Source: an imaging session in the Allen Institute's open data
# One picture in eight shifts the balance among interneurons in visual cortex

A mouse watched eight photographs flash on and off for an hour. Seven had broadly similar effects on the average activity of inhibitory neurons in its primary visual cortex. The eighth, number 62 in the image set, put them into a different state. Interneurons near the surface rose to nearly twice their usual height above baseline and stayed there, through the blank gaps as well as the flashes, for as long as that picture kept returning. The effect was about as large as that of the mouse breaking into a run.

The obvious reading is that image 62 is a powerful stimulus. The cells suggest the opposite. The interneurons that normally follow each flash most strongly gave this one about half their usual response, and a similar pattern appeared when the flashes ended, though not before they began. The high activity near the surface may be what these cells do when other interneurons stop holding them down.

## The circuit and the experiment

Cortical interneurons inhibit one another as well as excitatory cells. Other work has established the main classes. Parvalbumin cells restrain the cell bodies of pyramidal neurons, and somatostatin cells restrain their dendrites. Cells containing vasoactive intestinal peptide (VIP) and somatostatin cells inhibit each other. Layer 1 has its own interneurons, which also receive somatostatin input. A stimulus can therefore change which kind of inhibition prevails, as well as how much there is.

In this five-month-old male mouse, the calcium indicator jGCaMP8s was targeted to all inhibitory classes together. Eight planes, 37 to 304 µm deep and 400 µm wide, were each imaged about 11 times a second. They yielded 387 cell bodies clear of the edges of the field. I call the 203 cells at 37–156 µm the upper cells, and the 184 at 192–304 µm the lower cells. No cell's molecular class is known, so every class assignment below is a guess.

An image appeared for 250 ms, followed by 500 ms of blank screen. It repeated for a block of 10 to 77 flashes and then changed, and licking at a change earned water. This is the stage of training at which natural images replace gratings. The mouse caught 82% of changes in the first 20 minutes, 61% in the next and 22% in the last, against licks to about 12% of repeated flashes. It ran for 85% of the first period and 32% of the last.

Activity is given as ΔF/F, the percentage by which fluorescence exceeds a cell's baseline, which need not mean silence. The "gap level" is activity at the end of the blank, just before the next flash. The "flash response" is the rise from that level, in percentage points. Flash responses began within about 100 ms and peaked near 300 ms in every plane.

## Image 62 lifts the upper cells and keeps them up

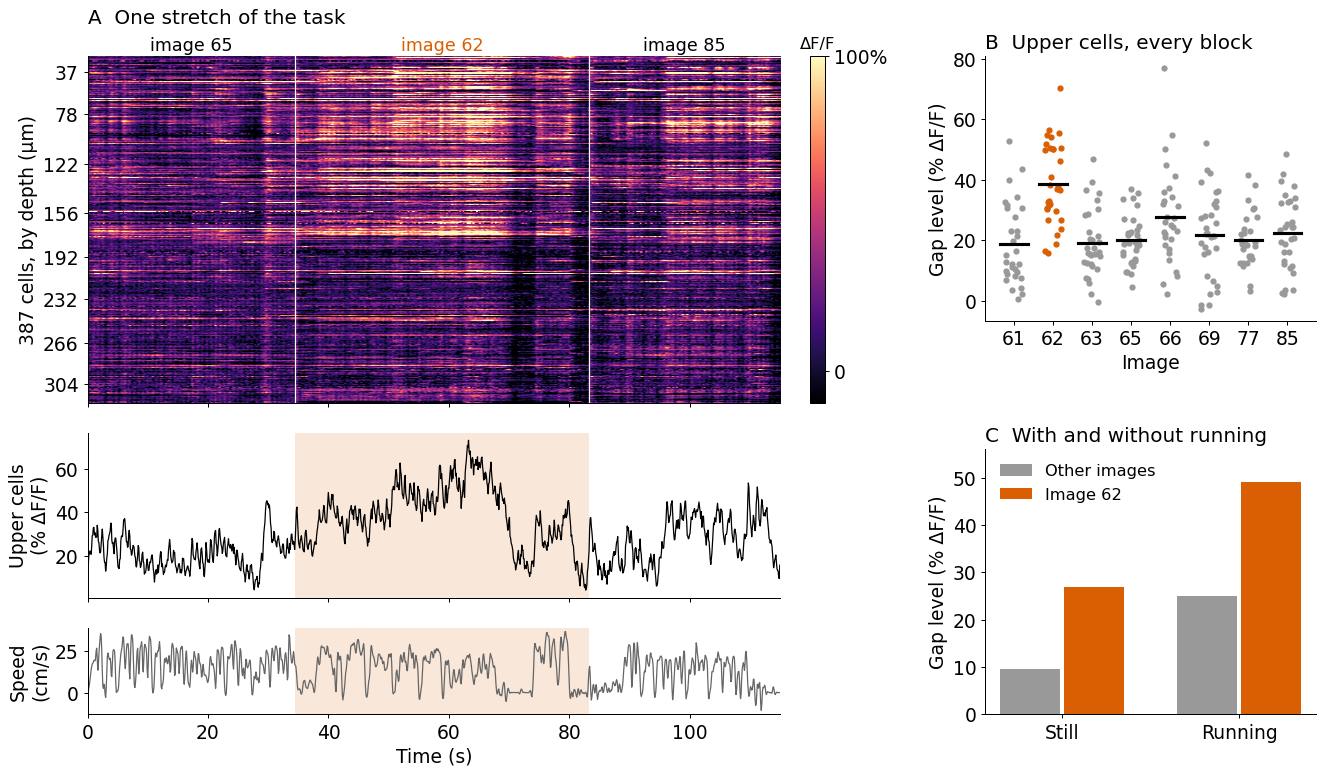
Once a block was under way, the upper cells had a gap level of 40% during image 62. For the other seven images it averaged 22%, with a range of 19–28% (panels A and B). Their flash response did not grow: it was 4.1 points for image 62 and 4.4 for the rest. The same small ripple rode on a much higher floor.

Image 62 significantly raised the gap level of 256 cells, two thirds of the population, including 77% of upper cells and 54% of lower cells. The mean increase was 16–20 points in each upper plane and 5–7 in each lower plane. With running, licking and elapsed time allowed for, all 31 blocks of image 62 lay above the median block of the other images. None of 20,000 shuffles of the image labels produced so large an effect for any image.

When no pause to drink intervened, the plateau reached about three quarters of its height within 1.5 s. It did not fade with repetition. The excess was 15 points on the fifth to eighth flashes and 20 points on the fourteenth to twenty-first. When another image took over, the excess halved in about 2 s and was gone in 5–6 s. Slow clearance of calcium probably contributes to these times. Simple piling up of larger flash responses is a poor explanation for the plateau, however, because the responses were no larger.

Running does not explain it either (panel C). Mean speed was 15 cm/s both for image 62 and for the rest. In the still mouse, image 62 lifted the upper cells from 10% to 27%, and in the running mouse from 25% to 49%. A still mouse viewing image 62 thus had upper interneurons about as active as a running mouse viewing the others. The increase in the raised cell bodies was nearly five times that in the surrounding mesh of axons and dendrites, and 230 cells remained raised with that background subtracted in full.

## A deeper minority loses its drive

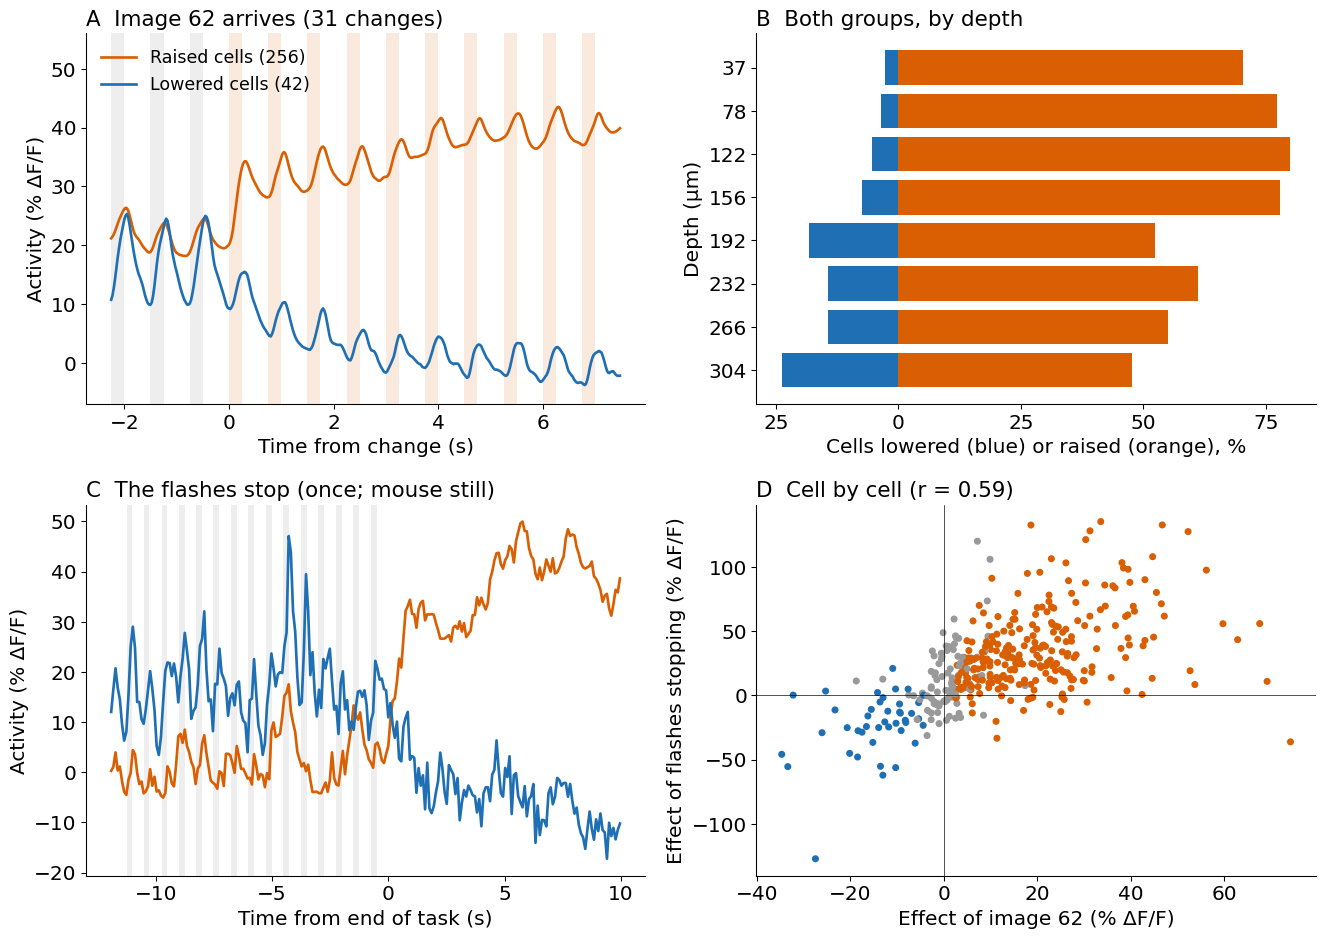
Forty-two cells, 11% of the population, went the other way (panels A and B). They made up 5% of upper cells and 17% of lower cells. The background around them brightened, and without its subtraction only about a third fell significantly. With the other seven images these lowered cells were vigorous flash followers, with a response of 11 points against about 5 in the raised cells. Image 62 cut their response to 4 points and their gap level from 15% to about baseline. The lower cells as a whole also gave their weakest flash response to image 62, 4 points against an average of 7.

The direction a cell took was a stable property. Across cells, the effect of image 62 in one half of the blocks predicted that in the other half with a correlation of 0.97. The groups also differed in their sensitivity to running, which added a median of 11 points to raised cells and about 5 to lowered cells.

The lowered cells moved first. On the very first flash of image 62, they had fallen short of their response to other changes by about 100 ms. The raised cells also started a little weakly, but caught up by 200 ms and were clearly ahead by 300 ms. They then stayed up through the blank, when they would normally have returned to their starting level. This lag of one or two imaging frames fits a release from inhibition, but would also fit slower excitation.

Other work offers a mechanism. In visual cortex, somatostatin cells favour high contrast and VIP cells favour low contrast (Millman et al., 2020, PMC7591255). In auditory cortex, strong sounds recruit somatostatin cells that suppress layer 1 interneurons, and blocking somatostatin output removes this suppression (Abs et al., 2018, PMC6226614).

My guess is that image 62 puts little contrast on the part of the visual field served by this patch of cortex. Somatostatin cells, perhaps among the lowered group, would then go undriven, releasing VIP and layer 1 cells. The pictures themselves were not available to check this. A group as large as the raised one must also include several classes.

The two groups were not a fixed seesaw. During the other seven images they tended to rise and fall together (correlation 0.39). Fluctuations left over after image and behaviour were allowed for were opposed during running (−0.28), but still shared during rest (0.29). If the groups do inhibit each other, common input often outweighs it.

## The end of the flashes brought a similar shift

The end of the task supplied an unplanned test (panels C and D above). The flashes stopped while the mouse was sitting still, and it neither ran nor licked until it set off 11 s later. The raised cells climbed from 2% to 38%, with 93% of them increasing. The lowered cells fell from 17% to just below baseline, with 83% of them decreasing, though only about half did so without background subtraction.

Cell by cell, this shift resembled the effect of image 62, with a correlation of 0.59. Among the other seven, images 66 and 77 came closest, at about 0.3. The two groups moved further apart than at any of 502 comparison moments during the other images. For these cells, image 62 looked rather like the removal of the pictures, as release from inhibition would predict.

The start of the session disagrees. Before the first flash, with the mouse running, both groups were quiet. The raised cells sat at 3% and rose to 22% when the flashes began. The absence of pictures is therefore not enough to produce the plateau. It may need recent stimulation, as a rebound would, or a state of arousal. Each transition happened only once, and what the screen showed outside the task is not documented.

## Nearly every cell follows the flashes, yet the gaps identify the image

Repeated flashes excited 353 of the 387 cells (91%) and suppressed only 7. With the surrounding background subtracted in full, the counts were 301 and 31. Each image excited 70–86% of cells, and half the cells answered all eight. On a sparseness scale from 0 (equal responses to all images) to 1 (a response to only one), the median cell scored 0.13. The background may exaggerate this breadth: full subtraction gave a score of 0.25 and left a quarter answering all eight. Broad tuning is expected of cells that pool input from many differently tuned excitatory neighbours.

This breadth did not make the cells uninformative. Almost every cell's gap level depended on the image (383 of 387). From a single gap, the population identified the current image with 99% accuracy in held-out parts of the session, where chance is 12.5%. Running and licking alone gave 13%. Lingering calcium contributes to this, so it is not evidence of a memory held in spikes.

In well-trained mice, most VIP cells are suppressed by familiar images and ramp up between them, whereas novel images excite them (Garrett et al., 2020, PMC7043888). The rarity of suppression here would suit an early stage of image training. But VIP cells are only a minority of interneurons, and one session cannot show learning.

## A change doubles the response for one flash

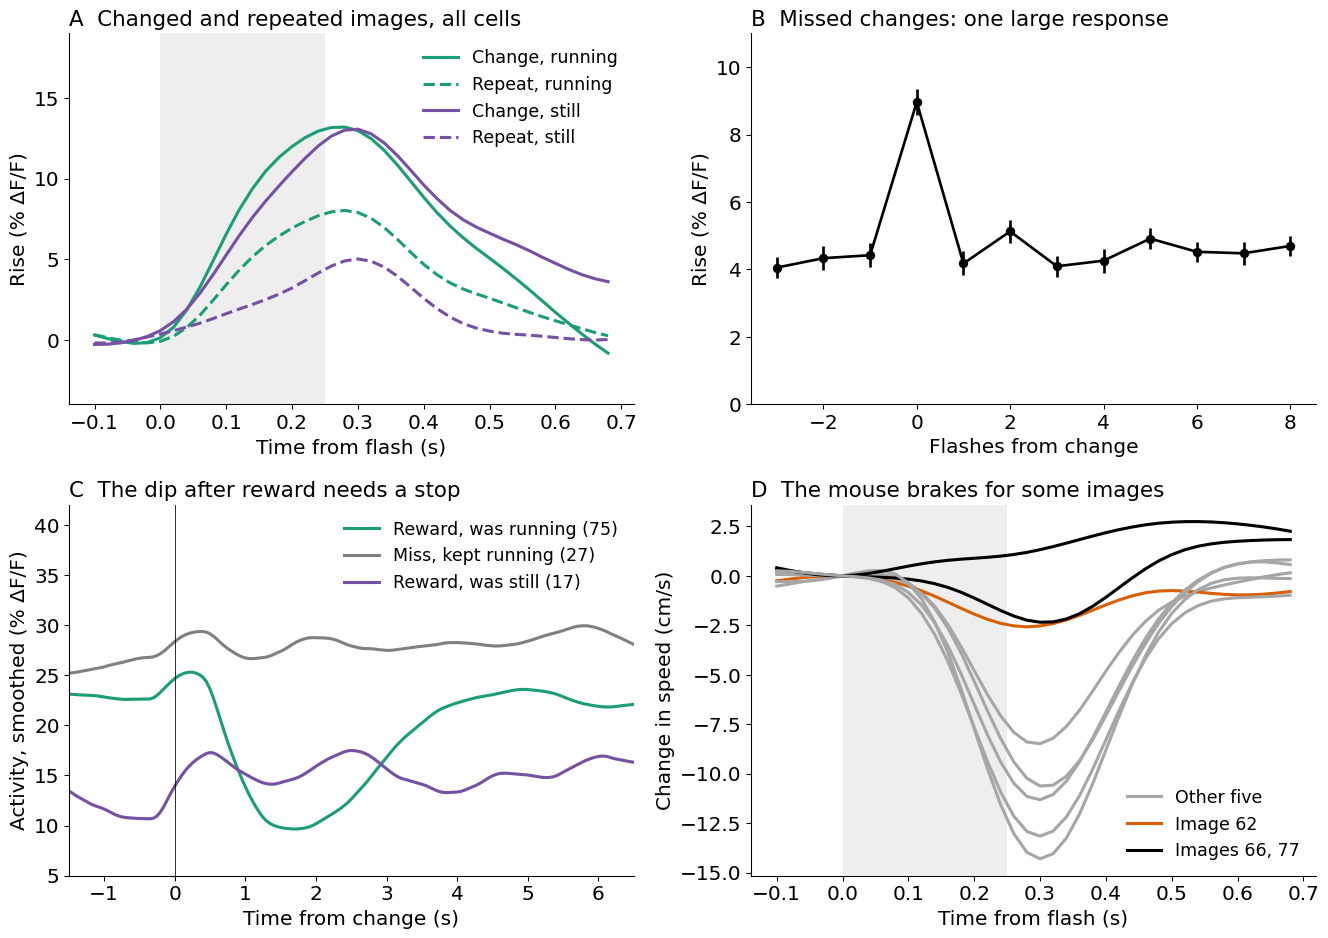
In its first quarter second, before the mouse licked, a changed image evoked 9.7 points against 4.8 for the preceding repeat. The increase was significant in 282 cells, and only 2 showed a decrease. It was 2.4-fold in the top three planes and 1.5- to 2-fold in the lower four. On missed changes, where drinking does not interfere, the response was back to its usual size on the very next flash and declined no further (panel B).

Running mattered more for repeats than for changes (panel A). It doubled the response to a repeat, from 2.9 to 5.9 points, but moved the response to a change only from 9.0 to 10.3. A change therefore stood out threefold in the still mouse and 1.7-fold in the running mouse, although stillness came mostly late, with fading engagement. One plausible account is that repetition depresses the inputs carrying that image, and running partly offsets the depression. A change may also briefly arouse a resting animal.

The change response said little about what the mouse would do. It was 10.4 points on hits and 9.0 on misses. With images, running and time allowed for, the difference was an unconvincing 0.8 ± 0.6 (standard error). Over the hour it slipped only from 10.6 to 9.0 points, while the hit rate fell from 82% to 22%. Responses to repeats during running likewise slipped from 6.0 to 5.1. The interneurons went on registering changes after the mouse had largely stopped reporting them, which suggests that the lapse arose further downstream.

## The dip after reward follows stopping

Activity rose with running in 346 cells and fell in only about ten. This agrees with reports that running during visual stimulation recruits VIP, somatostatin and parvalbumin cells alike (Pakan et al., 2016, PMC5030095).

That dependence produces what looks like a reward signal. Between 1.5 and 3 s after a detected change, 286 cells were less active than before it and 25 were more active. But the mouse usually stopped to drink (panel C above). When it had been running, the population fell by 11 points, and stops unrelated to a change gave a fall of 8. When it was already still, the population rose by 5 points after a reward, mostly in the lower cells. The cells most tied to running dipped most (correlation −0.68).

The dip is thus best explained by the loss of running-related drive. The rise at rest is harder to read, since activity did not rise after misses on which the mouse stayed still. It could include the reward activation of VIP cells described in another task (Szadai et al., 2022, PMC9683790), but across only 17 rewards it could not be separated from the small movements that accompanied drinking.

The mouse's running also depended on the picture (panel D). Even on repeats that drew no lick, it braked by 8–14 cm/s about 300 ms after each flash of five of the images. It braked by about 3 cm/s or less for images 62, 66 and 77. It also caught only 11 of 30 changes to image 62 and 6 of 26 to image 77, against 59% for the rest. Image 62 may therefore be a weak stimulus for the whole animal. Yet image 66 lifted the upper cells only to 28%, and image 77 raised no plateau, so neither poor detection nor smooth running is enough to produce the full effect.

## A few layer 1 cells are active in rare, shared episodes

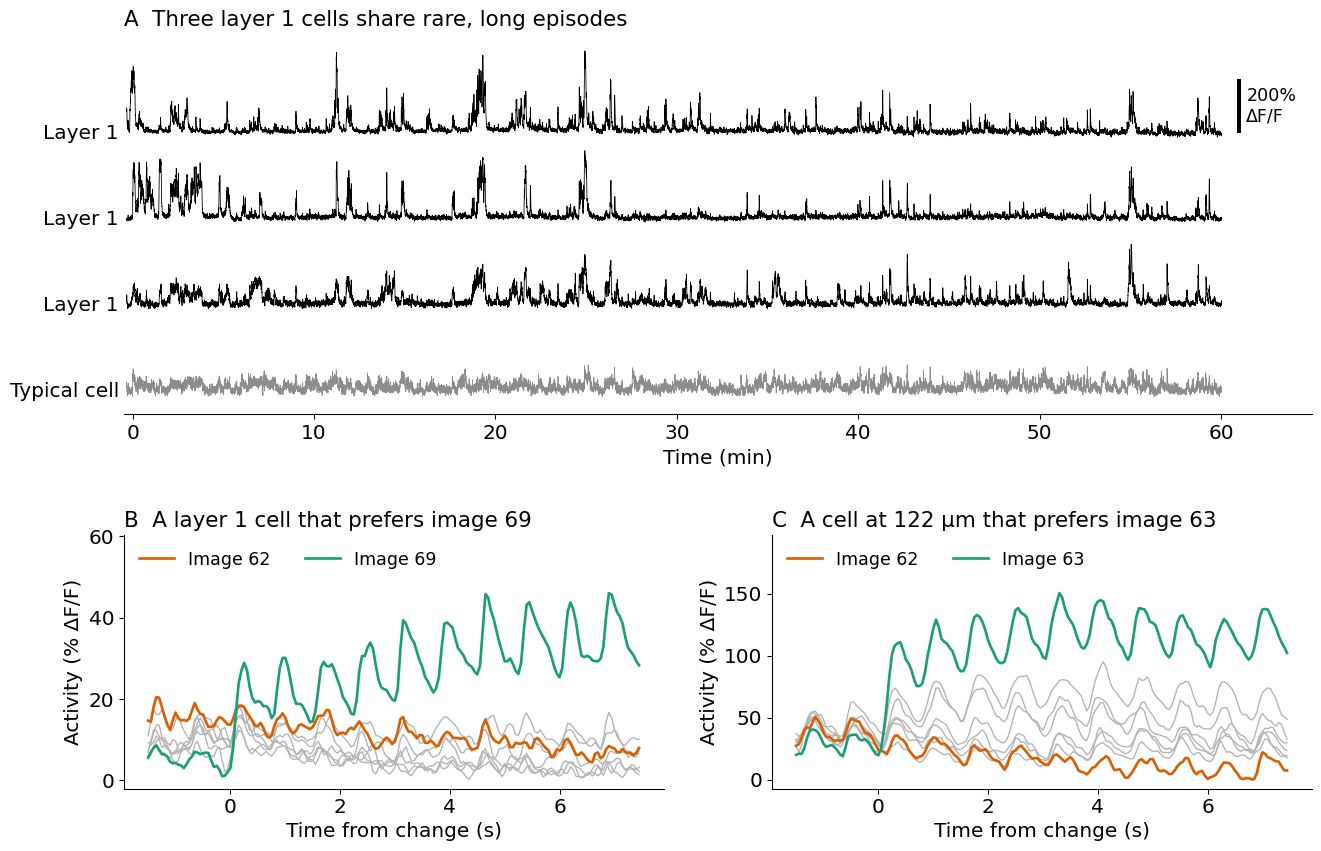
Most interneurons fluctuated continuously, without isolated events. The six whose activity was most concentrated in rare peaks all lay in the top two planes. Three of them, at 37 µm and 170–340 µm apart, tended to peak together (panel A). Each had 31–41 episodes in the hour that peaked above 100%. A typical episode lasted 3–5 s and the longest 30–38 s, and the largest reached 260–320%. Each cell spent only about 3–5% of the session above 100%.

At least two of the three were above that level together for 2.6% of the time, about seven times the chance rate. Their correlations of 0.6–0.7 survived allowance for images, running and licking, and about ten other superficial cells followed them nearly as closely. The mouse was usually running at an ordinary speed during these episodes, but the other upper cells were typically in the top tenth of their range. The trio may be high-threshold cells that respond only at the peaks of a shared input to layer 1, perhaps cholinergic input or feedback from other areas.

A few other cells defied the rule of broad tuning (panels B and C, other images in grey). One layer 1 cell averaged 41% during image 69 and 1–17% during the others, building up over several seconds. A cell at 122 µm averaged 116% for image 63, at most 48% for any other, and 4% for image 62. Such cells may sample a narrower set of excitatory inputs than their neighbours do.

## What remains open

These results come from one patch of cortex in one mouse, and calcium is a slow, indirect measure of firing. Pupil size and gaze were not available, so an arousal or eye response peculiar to image 62 remains possible. The upper and lower planes also formed the two halves of the microscope's paired scan, which may sharpen the apparent step between them.

What the session does show is that the identity of a picture can set the sustained activity of superficial interneurons about as strongly as locomotion does, while moving a deeper minority the opposite way. The proposed mechanism makes two testable predictions. The lowered cells should be rich in somatostatin cells, and a patch of cortex that views another part of the screen should single out a different picture.

